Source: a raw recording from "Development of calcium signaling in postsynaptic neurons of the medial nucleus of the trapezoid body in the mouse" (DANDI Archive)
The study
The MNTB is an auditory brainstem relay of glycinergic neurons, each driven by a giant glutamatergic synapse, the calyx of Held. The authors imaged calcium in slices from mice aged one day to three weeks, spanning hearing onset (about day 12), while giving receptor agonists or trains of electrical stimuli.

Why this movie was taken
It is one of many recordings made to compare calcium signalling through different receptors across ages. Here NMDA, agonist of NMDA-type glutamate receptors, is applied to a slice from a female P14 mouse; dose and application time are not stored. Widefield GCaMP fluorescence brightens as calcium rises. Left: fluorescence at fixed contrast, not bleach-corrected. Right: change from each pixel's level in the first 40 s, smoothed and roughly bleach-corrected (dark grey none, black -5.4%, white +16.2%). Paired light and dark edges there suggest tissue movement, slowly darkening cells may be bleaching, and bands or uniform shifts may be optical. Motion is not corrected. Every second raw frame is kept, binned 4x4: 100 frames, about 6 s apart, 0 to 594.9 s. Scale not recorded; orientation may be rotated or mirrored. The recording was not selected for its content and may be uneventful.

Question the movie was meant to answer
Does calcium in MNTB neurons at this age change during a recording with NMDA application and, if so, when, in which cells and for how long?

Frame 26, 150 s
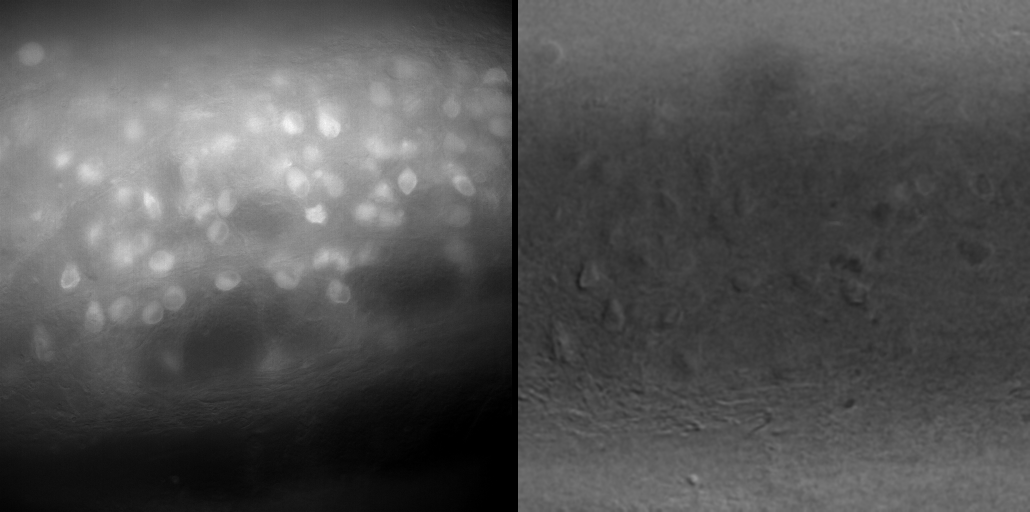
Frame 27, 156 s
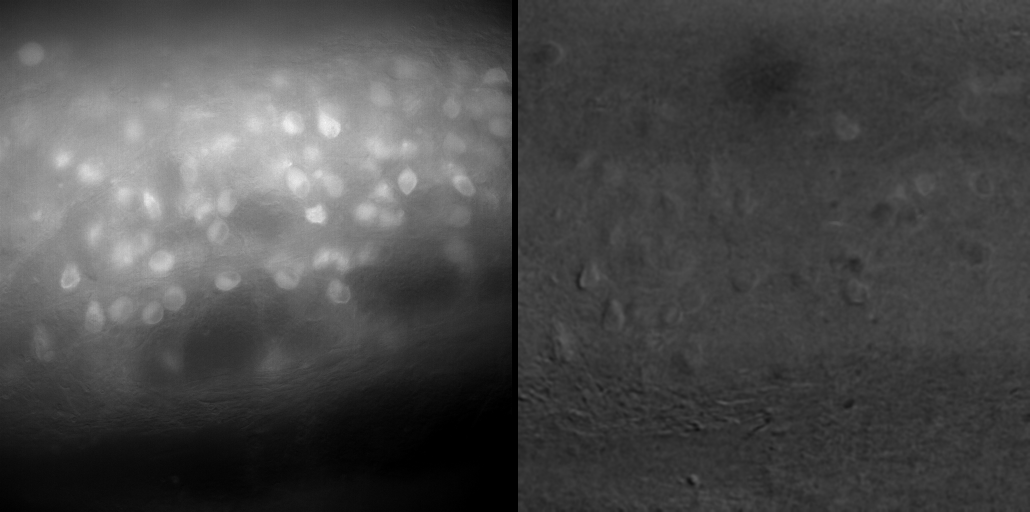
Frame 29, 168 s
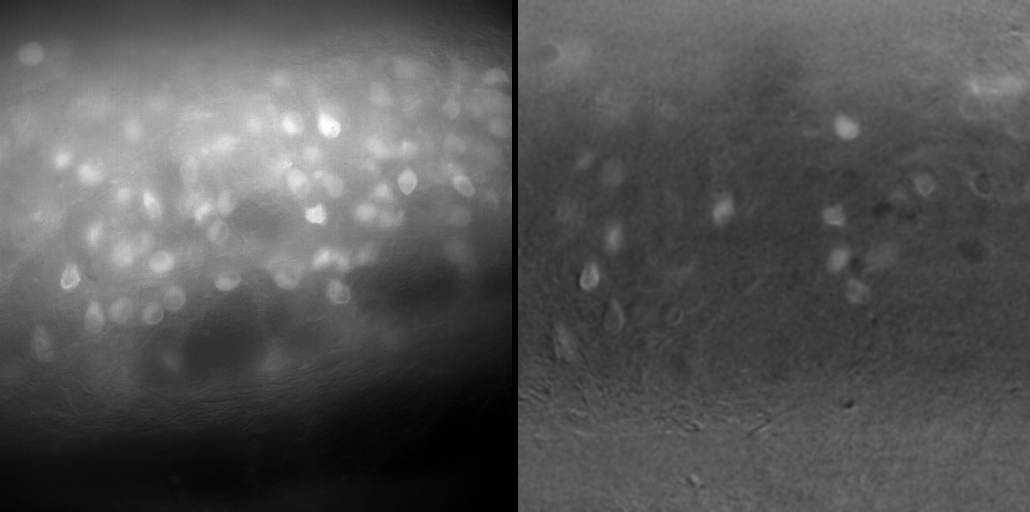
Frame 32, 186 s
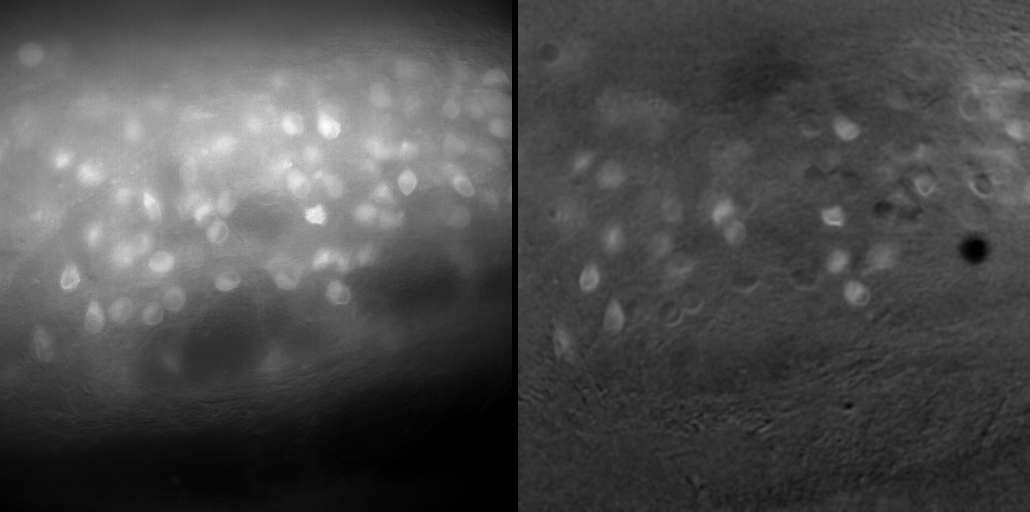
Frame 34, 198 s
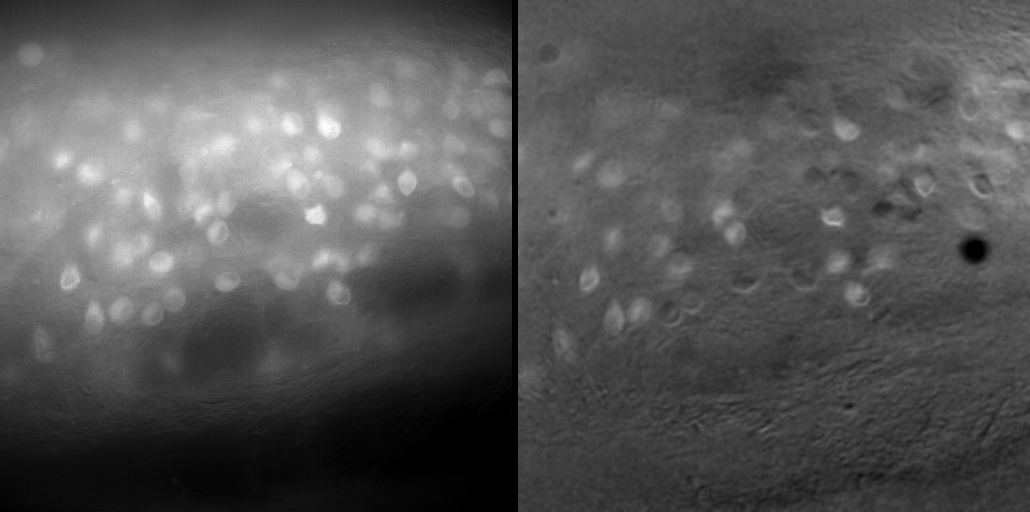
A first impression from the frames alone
First soma goes permanently dark just as its neighbours begin to raise calcium, with no visible rise of its own. Seen: a soma-sized round spot is faint at 168 s, black by 186 s, and still dark at 595 s. It keeps a clean disc shape, with no bright crescent beside it, while neighbouring somata gain paired edges. A cell that had only slid would leave a bright partner edge, so the fluorescence itself was lost. Known: GCaMP leaks out when a membrane fails, and GCaMP is also dimmed by acid. Inference: membrane failure is most likely, and strong acidification is a less likely alternative. The puzzle is the timing: the cell fails at response onset with no detected calcium overload, although a rise shorter than about 6 s could be missed. Black only means a fall of 5.4% or more, so the true size of the loss is not readable from the map.

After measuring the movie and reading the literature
One nerve cell fades away as NMDA arrives
In a mouse brain slice, one blurred nerve cell lost all its visible glow over about a minute, starting as other cells began answering NMDA and with no flash of its own; it probably burst and leaked its dye, but neither that nor a role for NMDA was tested.

Two things could not be tested here: whether the membrane broke, and whether NMDA did it. There is no dye-exclusion signal, no second colour and no drug-free recording.

What was seen is real. One blurred round soma is plain in the raw panel before the event and gone afterwards. Against its own surround it keeps 0.88 of its contrast at 168 s, 0.36 at 186 s, about zero by 216 s, and never recovers. The fall is one exponential, starting at 166.6 s with a time constant of 28 s. In an automated search, 2 of 104 somata in this movie fell abruptly, and only this one completely.

It neither slid nor drifted out of focus: movement was about a pixel and the lost light kept one radial shape, where defocus would have spread it. No calcium rise preceded it at 6 s sampling; half the raw frames are missing, so a shorter one could hide. Binning and the change map cannot create the loss, which shows in the raw panel, though the map hides its size.

Complete, lasting, exponential loss is what leakage of a soluble protein should look like. That is inference; acid quenching is less likely, and no halo of released dye was seen. The missing overload could mean the cell was already injured. Acute slices contain bright, calcium-filled neurons that ignore NMDA (PMC11232372). Evidence for that here is mixed: the cell was fading faster than most before its loss, but its brightness was ordinary.

The timing is suggestive only. Twenty-four of 68 responding somata began at 156-168 s, yet the nearest neighbour, 33 px away, began at about 180 s, after the loss started. A broad deep shadow began at about 75-85 s, before any response, and a second soma collapsed at 222 s. So 'first' is doubtful and the coincidence may be chance.

Among five other movies, one NMDA slice from another animal has a clear counterpart, a soma collapsing from 236 s, though after a small rise. A P7 slice has a weak candidate. The DHPG movie shows no abrupt loss, only one dim soma fading slowly.

The source paper averaged 8-12 in-focus cells per slice, so this cell would be left out; no passage found mentions cell loss. Vanishing fluorescence is already used as a marker of neuronal death (PMC12034461). This is a well-timed example of a known event, useful as a caution that a dark cell in such maps can be a lost cell.

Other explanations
1. Acidification or quenching with intact membrane (about 10%). For: acid dims GCaMP (established knowledge). Against: contrast reaches zero and does not recover in over 400 s. Not tested: tdTomato was not recorded.
2. Focus change or the cell moving away (about 5%). For: tissue drifts about 4.7 px and cells blur later. Against: about 1 px during the loss, fixed loss profile, neighbours persist.
3. Calcium falling from a chronically high level (about 5%). Against: unlikely on NMDA; resting cells stay visible; the cell was not unusually bright.
4. Bleaching, display or processing (about 2%). The 4x4 binning, frame skipping and dF/F map cannot create it, since it is local, abrupt and visible in the left panel. They do hide its size (map clips at -5.4%) and any event under 6 s.
5. Opaque debris (about 3%). Against: the soma is removed just to the level of its surround.

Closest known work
NEAREST: PMC11232372 (opened by keyword): acute neonatal mouse cortex slices, GCaMP6s with propidium iodide. Same: injured neurons stay bright and do not respond to NMDA puffs (0 of 39), clustering near the surface with propidium-positive cells. Different: in the passages returned, no filled cell is timed losing its GCaMP; our cell was not notably bright. Left as new: only the time course of one soma's loss in MNTB.
PMC12034461 (opened by keyword): vanishing fluorescent protein used as the sign of neuronal death. Different: hypoxic injury, hours to days, called 'quenching'.
PMC8167089 (opened by keyword): membrane disruption in ferroptosis loses Fluo-4 after a sustained calcium rise. Different: cell lines, small dye, hours.
PMC10657445 (not opened; abstract): NINJ1 and membrane permeabilisation; general mechanism.
PMC13679670 (opened): source paper, no mention found.

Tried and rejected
Display gamma: exponent 1/1.2 reproduced the dF/F panel best (slopes 0.93-0.96; 1.2 gave 1.11-1.24). The blob-loss search recovered both visible losses here (positive control) but also gave false hits from motion, focus and clipped pixels, rejected by eye; not every minor hit was inspected. Its first version was swamped by calcium decays. A search for a halo of released dye found nothing beyond a few counts, so released dye itself was never seen. The test that the cell was calcium-filled failed: brightness rank 0.53. The same comparison for spot 2 and rec_16244285 did not finish (script error). Nine literature searches found no timed GCaMP loss from single neurons on NMDA arrival.

